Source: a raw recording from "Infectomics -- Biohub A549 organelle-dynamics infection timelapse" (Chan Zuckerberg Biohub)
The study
Live A549 human lung adenocarcinoma cells carrying a fluorescent organelle reporter and a viral-infection sensor are filmed in 3D on Mantis, a label-free and light-sheet microscope, uninfected or infected with Zika or dengue virus, to follow organelles over time.

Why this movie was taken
It is one field of the uninfected control (well B4; no virus or vehicle added), for comparison with dengue-infected wells (MOI 5). Top: fluorescence, green = SEC61B (endoplasmic reticulum), magenta = mCherry infection sensor. From general knowledge, not the record, such sensors are anchored in the ER and move into the nucleus once the viral protease cuts them. Bottom: label-free phase of the same field, one plane. 50 frames, 26.6 min apart, 3.5 to 25.24 h after the plate's other wells were infected (taking the archive's time as the first frame); 0.182 µm per pixel. The fluorescence is a projection that may not span the whole cell depth, with gamma 0.7 and fixed contrast; the brightest parts can saturate. Bleaching, drift and focus are uncorrected. Fields of one well may overlap. The field was not chosen for any event and may be uneventful.

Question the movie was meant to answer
Without virus, what do the ER marker, the sensor's location and the cells' shape, movement and division do over about 22 h, and does anything change?

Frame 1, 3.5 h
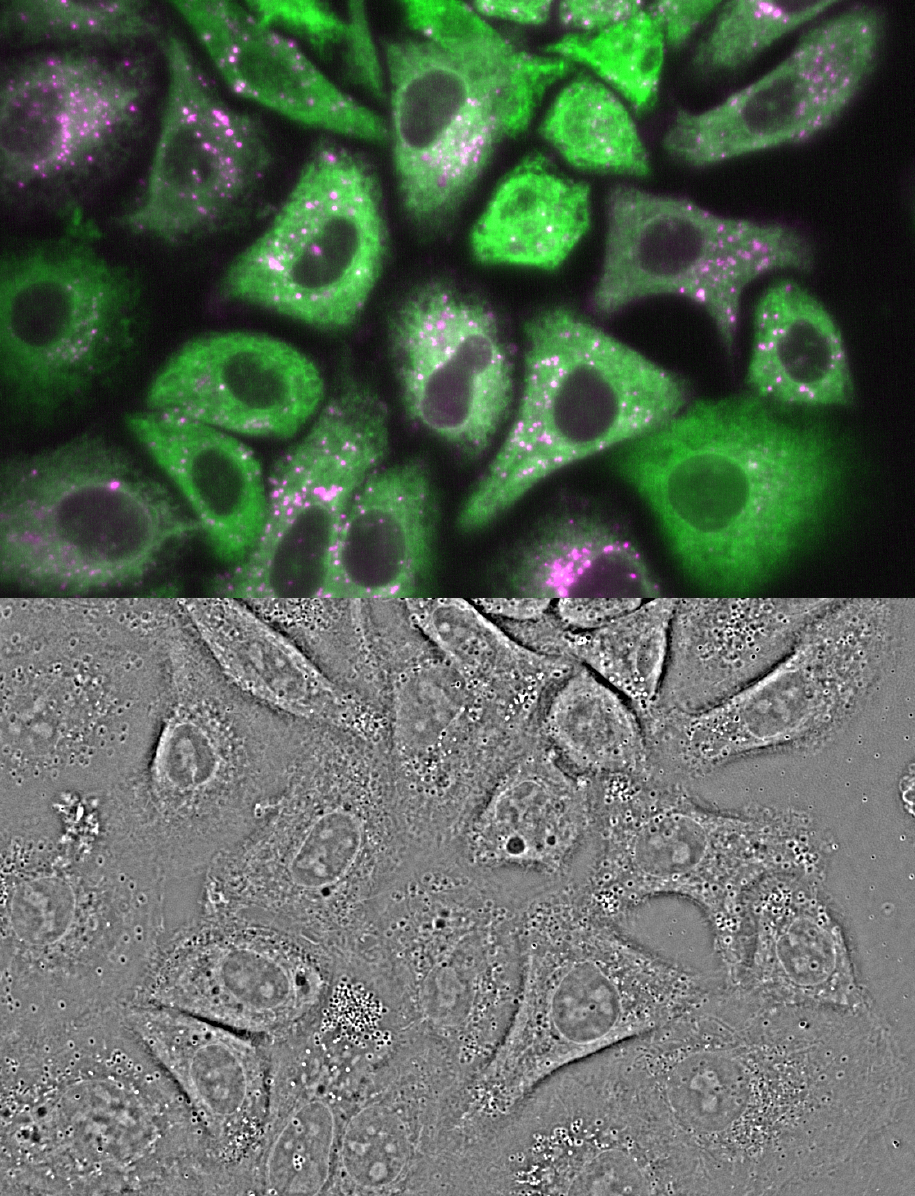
These A549 cells, a lung adenocarcinoma line with alveolar type II-like features, carry two reporters. SEC61B, a tail-anchored subunit of the translocon that feeds new proteins into the ER, marks that membrane network and the nuclear envelope continuous with it. The mCherry sensor should stay out of the nucleus unless a flavivirus protease, active at the ER where these viruses replicate, cuts it free. With no virus here, the film tests how far ER pattern, sensor location and cell behaviour drift on their own.

The cells begin spread, attached and in interphase: nuclei are intact with distinct nucleoli in phase, and no mitotic figure is evident. SEC61B fills the cytoplasm, densest around nuclei and thinning toward flat margins, and outlines the nuclear rim in the large spread cell. Its level differs widely between neighbours, probably from uneven expression plus thickness, since compact cells look brightest. The sensor is excluded from nuclei, as expected without protease, but much of it sits in cytoplasmic puncta, often clustered beside the nucleus. These are probably lysosomes, where mCherry resists degradation, though aggregates are possible. One cell has a two-lobed nucleus or two touching nuclei, not unusual in a cancer line. Open gaps leave room for migration and division.

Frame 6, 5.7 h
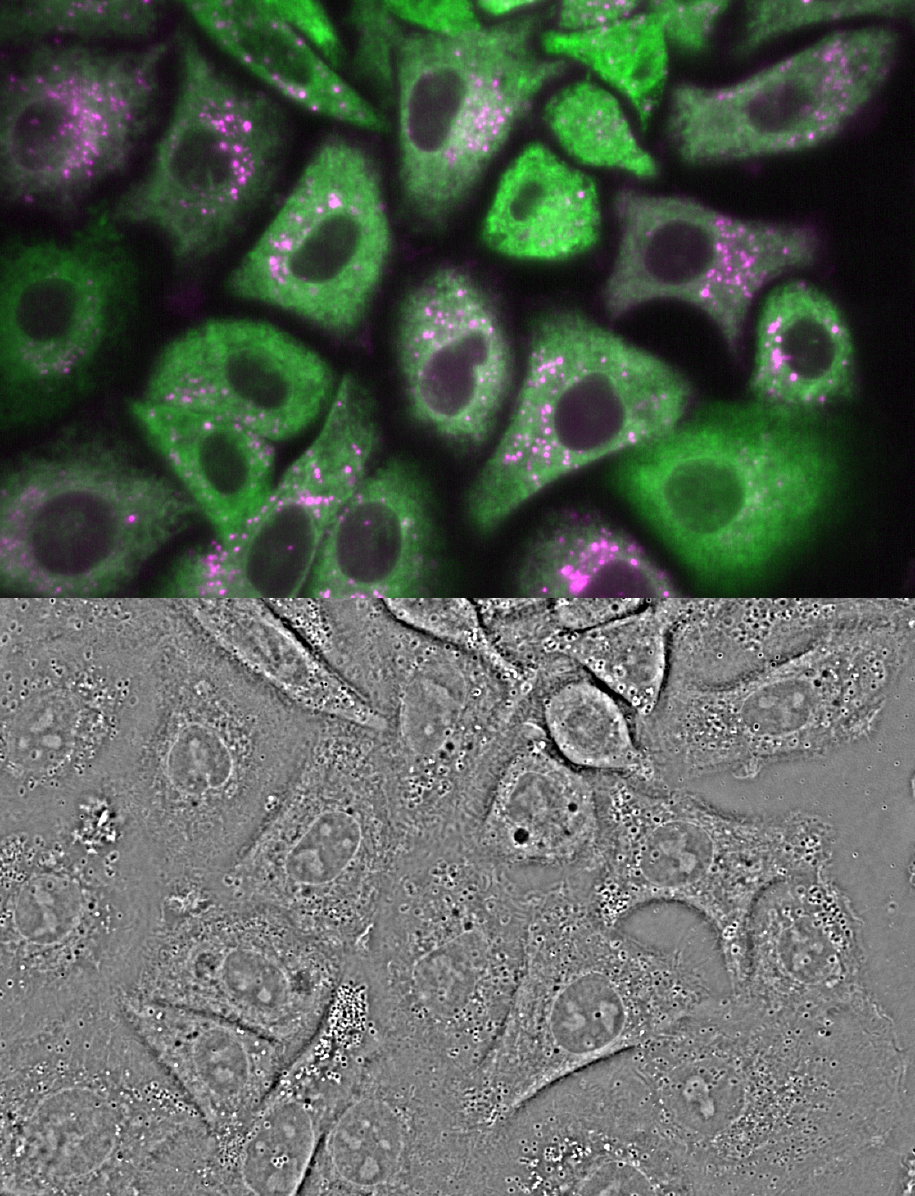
The uninfected cells remain in interphase, slowly remodelling their shape while their organelles move much faster. Sensor puncta rearrange from one frame to the next inside nearly stationary cells, and in the small cell beside the open gap they gather on one side of the nucleus. This mobility fits vesicles, probably lysosomes carried along microtubules, better than fixed aggregates, though tracks cannot be followed at 26.6-min spacing. Nuclei gain no clear sensor signal, so nothing suggests cleavage.

SEC61B follows each cell's outline as it changes. One puncta-rich cell draws its broad, feathery margin into a sharp process wedged between neighbours, and the compact cell near the centre becomes smoother-edged. These are modest actomyosin and adhesion adjustments, without much net migration. SEC61B signal is already about 10-30% weaker in cells that hardly move, while sensor signal shows no common fall. Bleaching of the ER marker probably explains this rather than ER loss, and it helps the nucleus of the once-saturated compact cell stand out. The two-lobed nucleus alternates between looking divided and continuous; its joined outline now favours one lobed nucleus, with apparent separation varying with orientation or focus. No cell divides.

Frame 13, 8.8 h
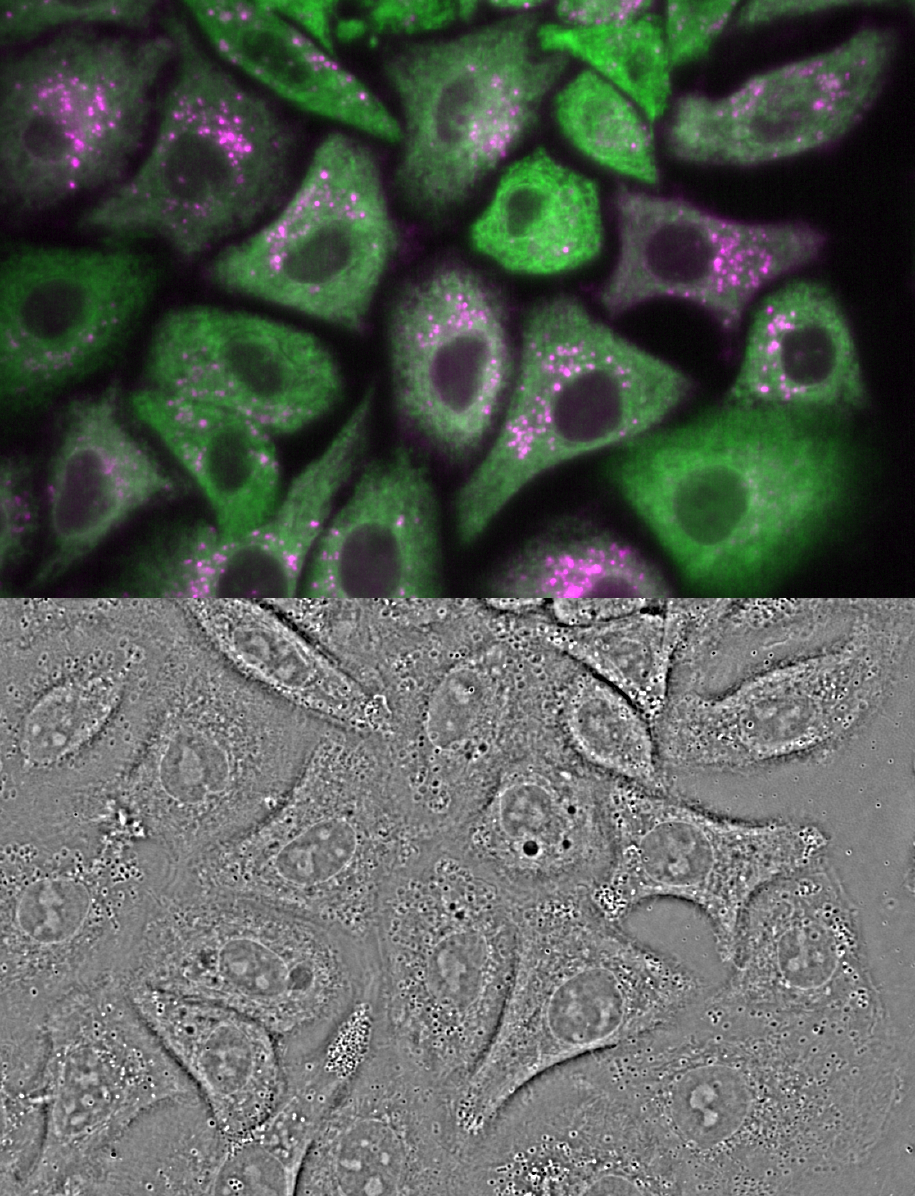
One uninfected cell has completed division, so this control population is cycling. The large, flat cell at the lower left has an intact interphase nucleus at 7.0 h. At 7.5 h it is still spread, but its nucleoli and nuclear rim have gone in phase and SEC61B extends across the former nuclear area, so the nuclear envelope is probably breaking down. By 7.9 h it is two small, rounded daughters side by side, with thin fibres probably left on the substrate as it rounded up. Rounding, chromosome alignment and furrowing therefore fit largely within one 27-min interval, and metaphase itself was not caught. By 8.4 h the daughters are respreading, and by 8.8 h the one fully in view is flat and angular, with a re-formed nucleus and nucleoli.

SEC61B surrounds that new nucleus and the sensor shows no clear nuclear build-up. Nuclear envelope breakdown thus left no false infection signal, as expected of a sensor that stays membrane-anchored.

Elsewhere, the compact cell near the top flattens and elongates, its nucleus becoming clear in phase; its weaker SEC61B may reflect thinning, on top of the field-wide fading of the marker. The lobed nucleus now looks like a single oval, supporting one nucleus that changes shape or orientation.

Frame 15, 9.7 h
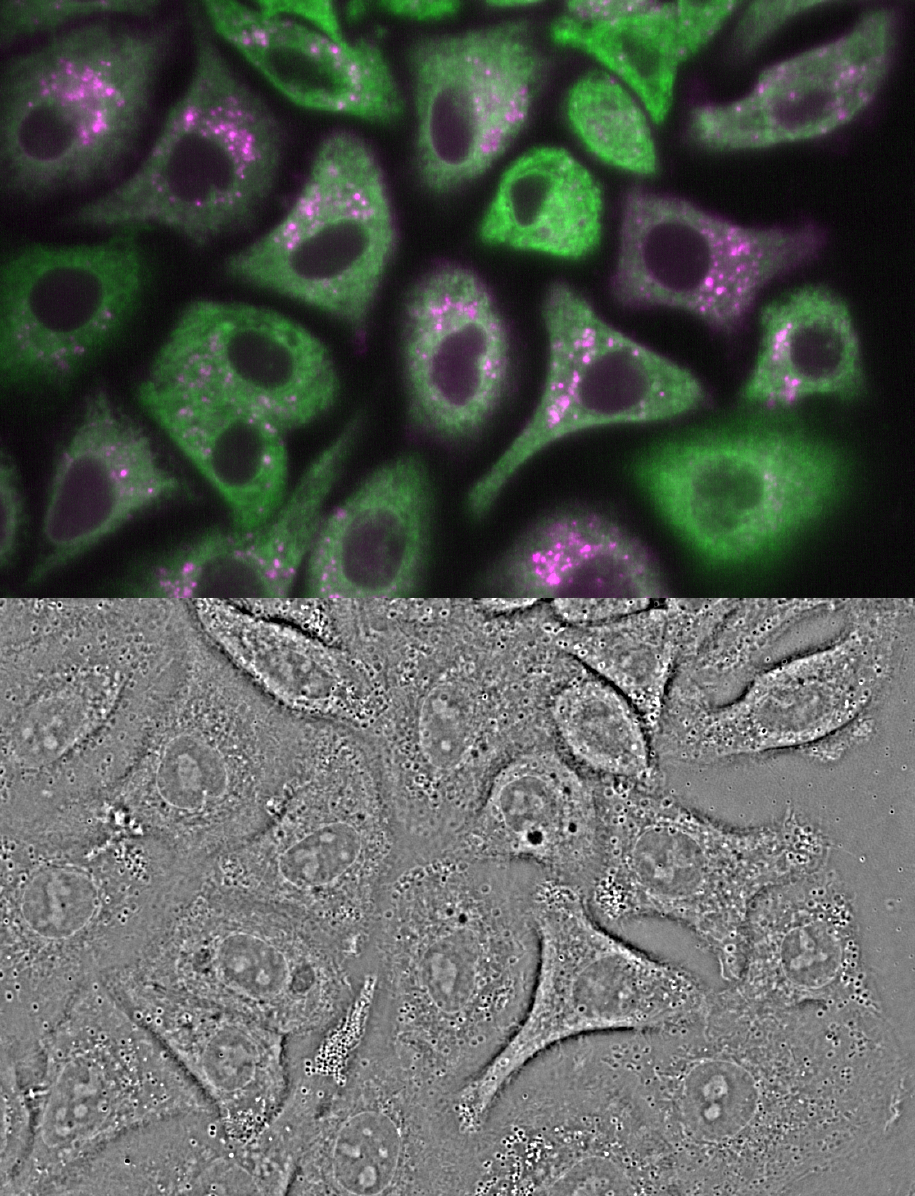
One uninfected cell is contracting and polarising. The broad triangular cell right of centre pulls in both flanks, mostly by 9.3 h, and becomes three-cornered with a long, thin tail. Its nucleus shifts away from that tail while the tail tip barely moves. Smooth inward-curving margins stretched between corner contacts suggest actomyosin tension pulling against adhesions, probably the start of migration, though this could be a passing shape change. Sensor puncta stay on the tail side of the nucleus and line up along the narrowed cytoplasm, and SEC61B fills the tail, so the ER is redistributed with the cell shape.

The oval neighbour's nucleus acquires a clear notch by 9.7 h, showing that nuclear outlines deform in interphase. Nuclei stand out more sharply in tall cells but blur in the large flat cell, probably a focus shift rather than sensor movement. No division is evident, and nuclei still lack sensor build-up.

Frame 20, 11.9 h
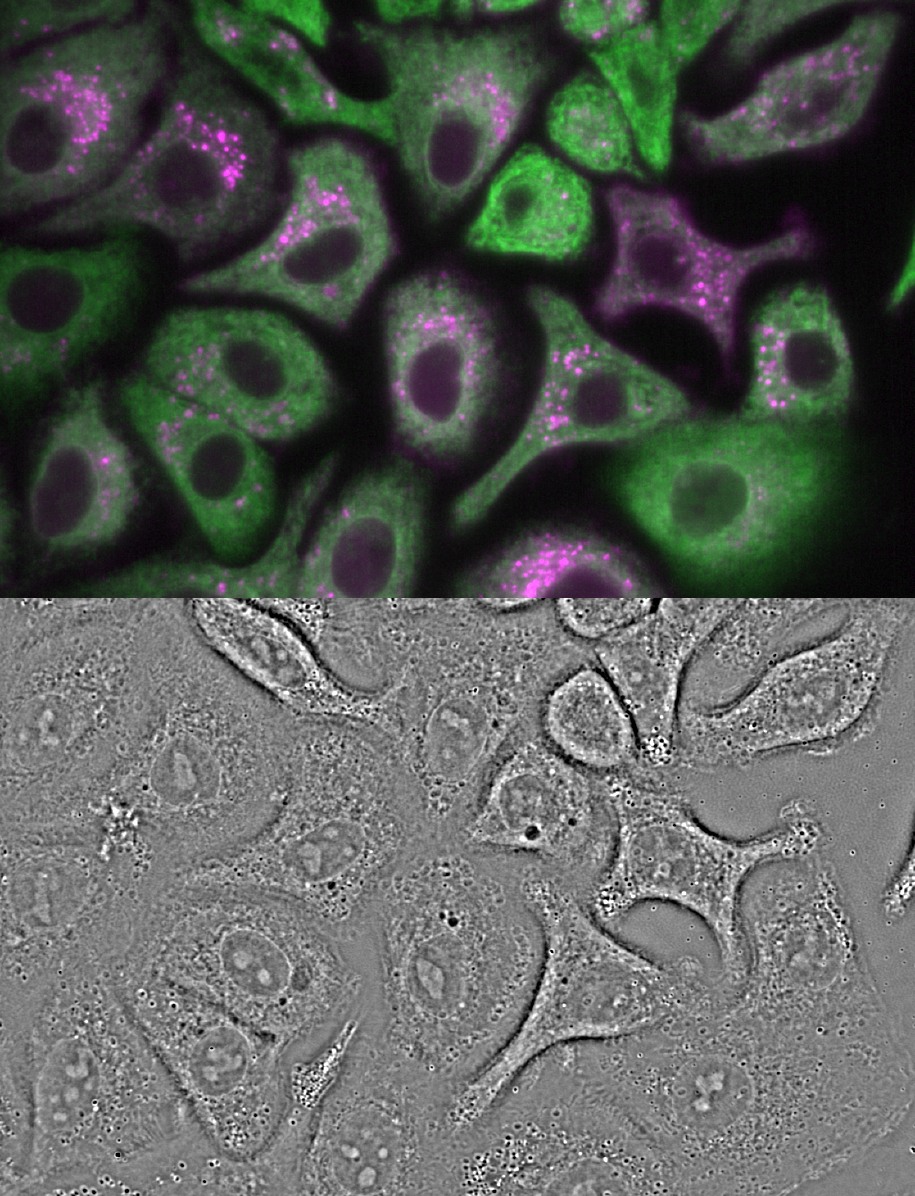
Contraction spreads through this uninfected population without visible migration or completed division. The sensor-rich cell beside the open gap pulls in its margins, mostly by 10.6 h, leaving a four-cornered body anchored by narrow arms. Its puncta loosen from a juxtanuclear cluster and scatter toward the arms, probably because vesicle transport follows the reshaped cytoplasm. The elongated cell at the top likewise narrows and, by 11.0 h, stretches a process to its neighbour.

The triangular cell keeps its long tail for two hours without advancing relative to neighbours, so the earlier guess of starting migration is weakened; stable tension against adhesions fits better. The paired cells at lower left, whose ER appeared continuous, now show a clear boundary, confirming two separate cells that had probably overlapped.

A small oval cell near the top rounds up and loses clear nucleoli in phase, perhaps approaching mitosis, although contraction or focus could explain this. Some nuclei look less dark in fluorescence, probably from overlying cytoplasm or focus; sensor does not accumulate there.

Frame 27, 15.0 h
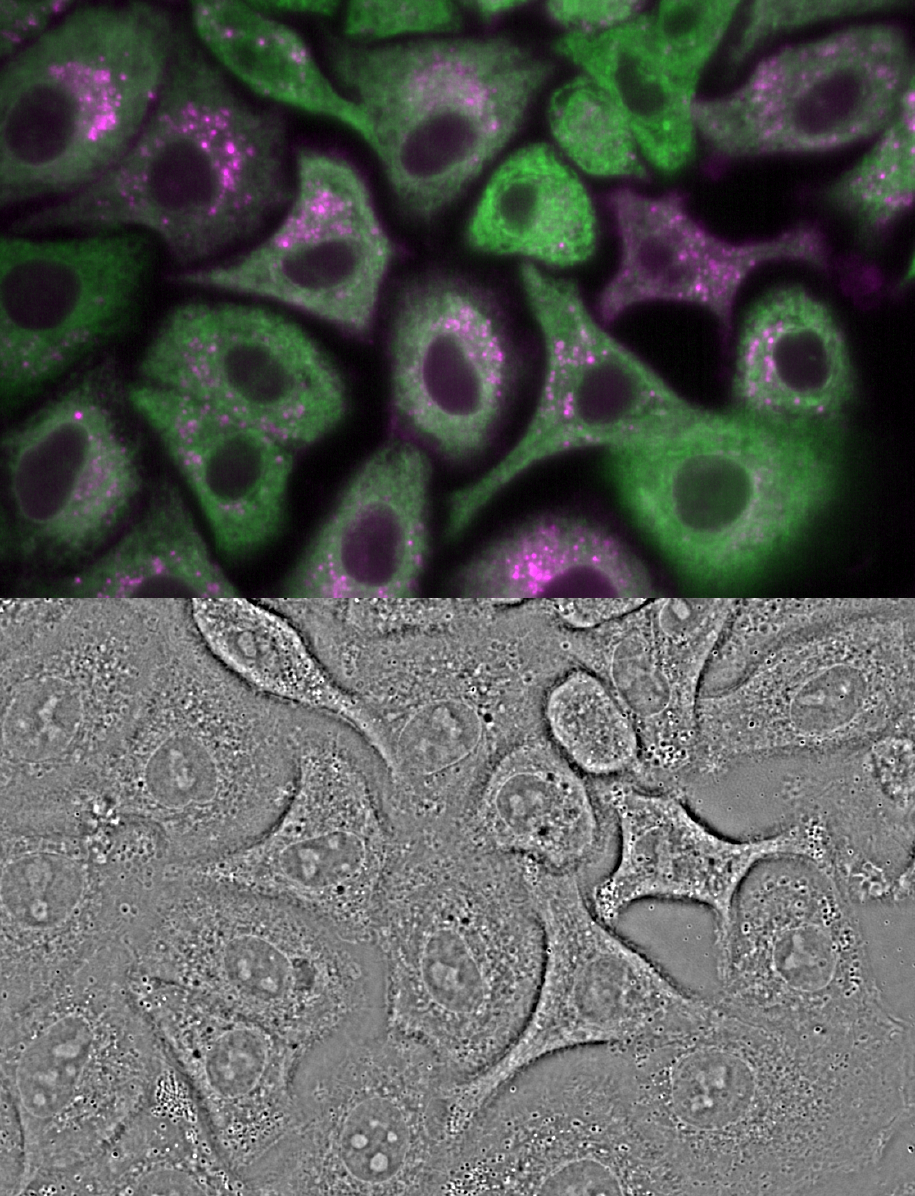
The uninfected cells now mostly relax and respread, with some motility and no division seen in this interval. The elongated cell at the upper right broadens and flattens, revealing its nucleus and nucleoli by 15.0 h, and the wedge-shaped cell beside the small oval one widens in the same way. The triangular cell pushes its right corner over or against its large neighbour by about 14 h yet keeps its tail, while the four-cornered cell holds its arms. Contraction therefore comes and goes cell by cell, as expected if actomyosin pull and adhesion are regulated locally.

A thin process at lower left retracts between 12.4 and 13.3 h, probably after its adhesions released. A puncta-bearing cell enters the right-hand gap by 14.6 h, so open space is being occupied by movement.

The small oval cell has stayed compact for three hours without dividing, which argues against the imminent mitosis suggested earlier. Sensor puncta keep rearranging in the cytoplasm, but nuclei stay sensor-poor, with no sign of cleavage.

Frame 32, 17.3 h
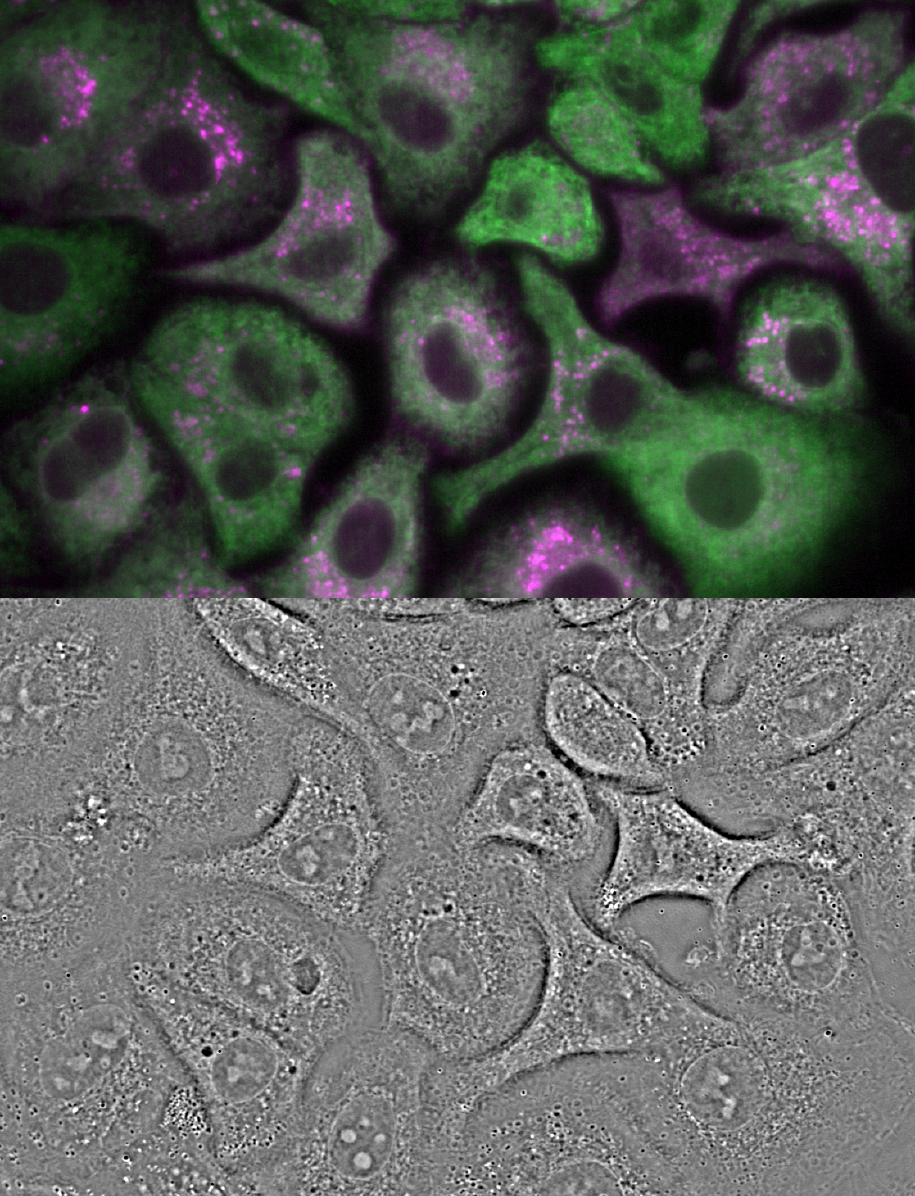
Migration is now the main change in this uninfected field. The puncta-rich cell at the right-hand gap keeps advancing, its large nucleus entering the field from 15.9 h while its SEC61B-filled front narrows to a point between neighbours by 17.3 h. Its sensor puncta lie ahead of the nucleus. Many migrating cells keep the centrosome and its vesicles there, which probably explains the arrangement, though neither is labelled here.

The small oval cell stretches into a teardrop, further weakening the mitosis idea, and the compact bright cell becomes angular from 16.4 h, probably through new adhesions. In the upper cell of the lower-left pair, a round body beside the nucleus is clearly SEC61B-free here. It has been visible in phase since the first frame, switching between dark and grey with focus, so it is a long-lived inclusion, probably a vacuole or engulfed material. At far lower left, a nucleus becomes deeply cleft without any mitotic stage, so a fold fits better than division.

The four-cornered cell's nucleus fades, returns and fades again, suggesting focus or overlying cytoplasm rather than sensor release.

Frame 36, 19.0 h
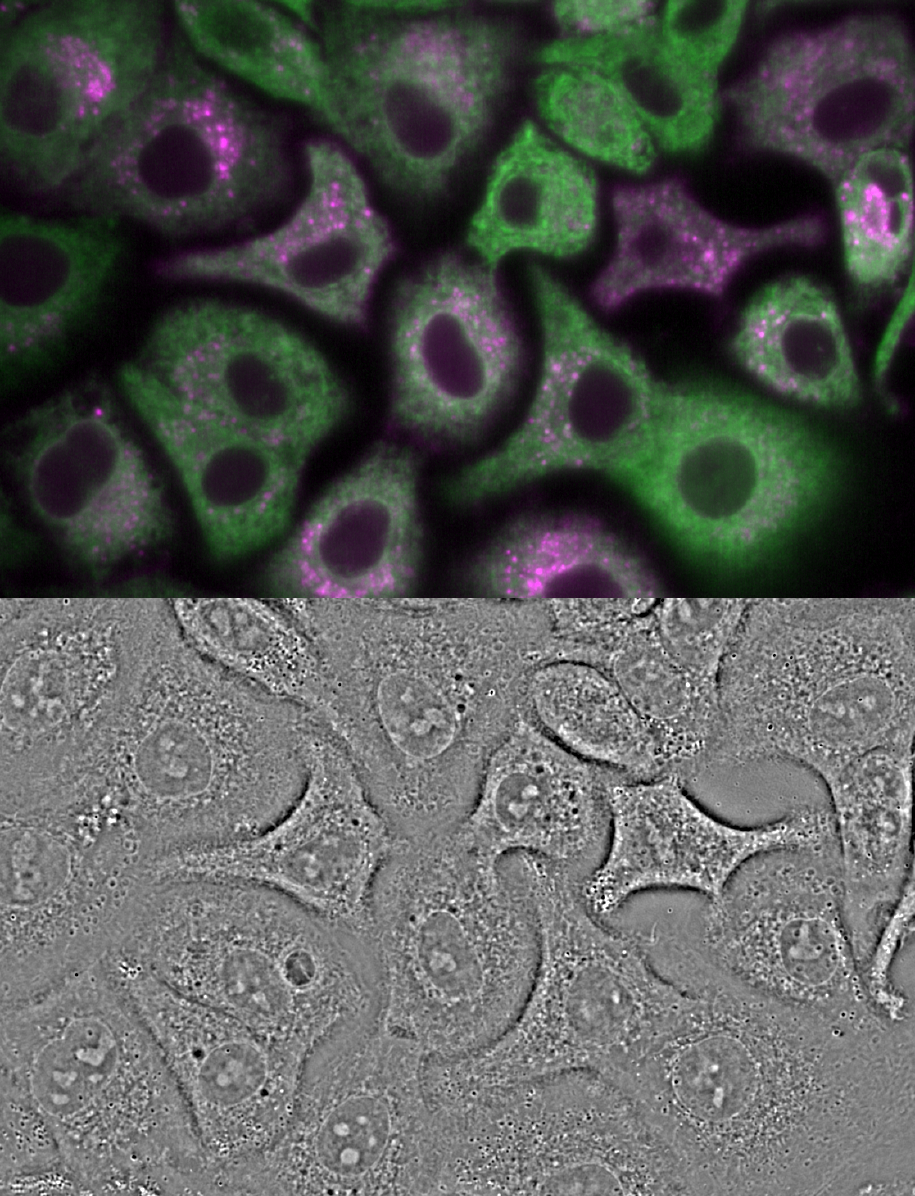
The puncta-rich cell at the right-hand gap abandons its advance and probably divides. Its front is still extended and its nucleus large at 17.3 h. By 17.7 h it has pulled in, leaving retraction fibres, with its puncta gathered into a round cluster and no clear nucleus in view. At 18.1 h a rounded body only about 10 by 12 µm takes its place, reopening space beside the four-cornered cell. That matches the daughters of the earlier division, which suggests one daughter of a pair whose sister lies outside the field. It flattens from 18.6 h, and by 19.0 h a small, elongated cell has respread there. No chromosomes or sister are in view, so contraction alone is not excluded.

Sensor puncta crowd the rounded cell's centre, then form a curved band beside darker, nucleus-like areas. Crowding of cytoplasmic vesicles in a smaller volume explains this better than protease cleavage.

The triangular cell broadens its upper arm and its flanks soften in phase, suggesting some tension is released. The compact SEC61B-rich cell extends a pointed corner toward its upper neighbours by 18.1 h. Other nuclei remain sensor-poor.

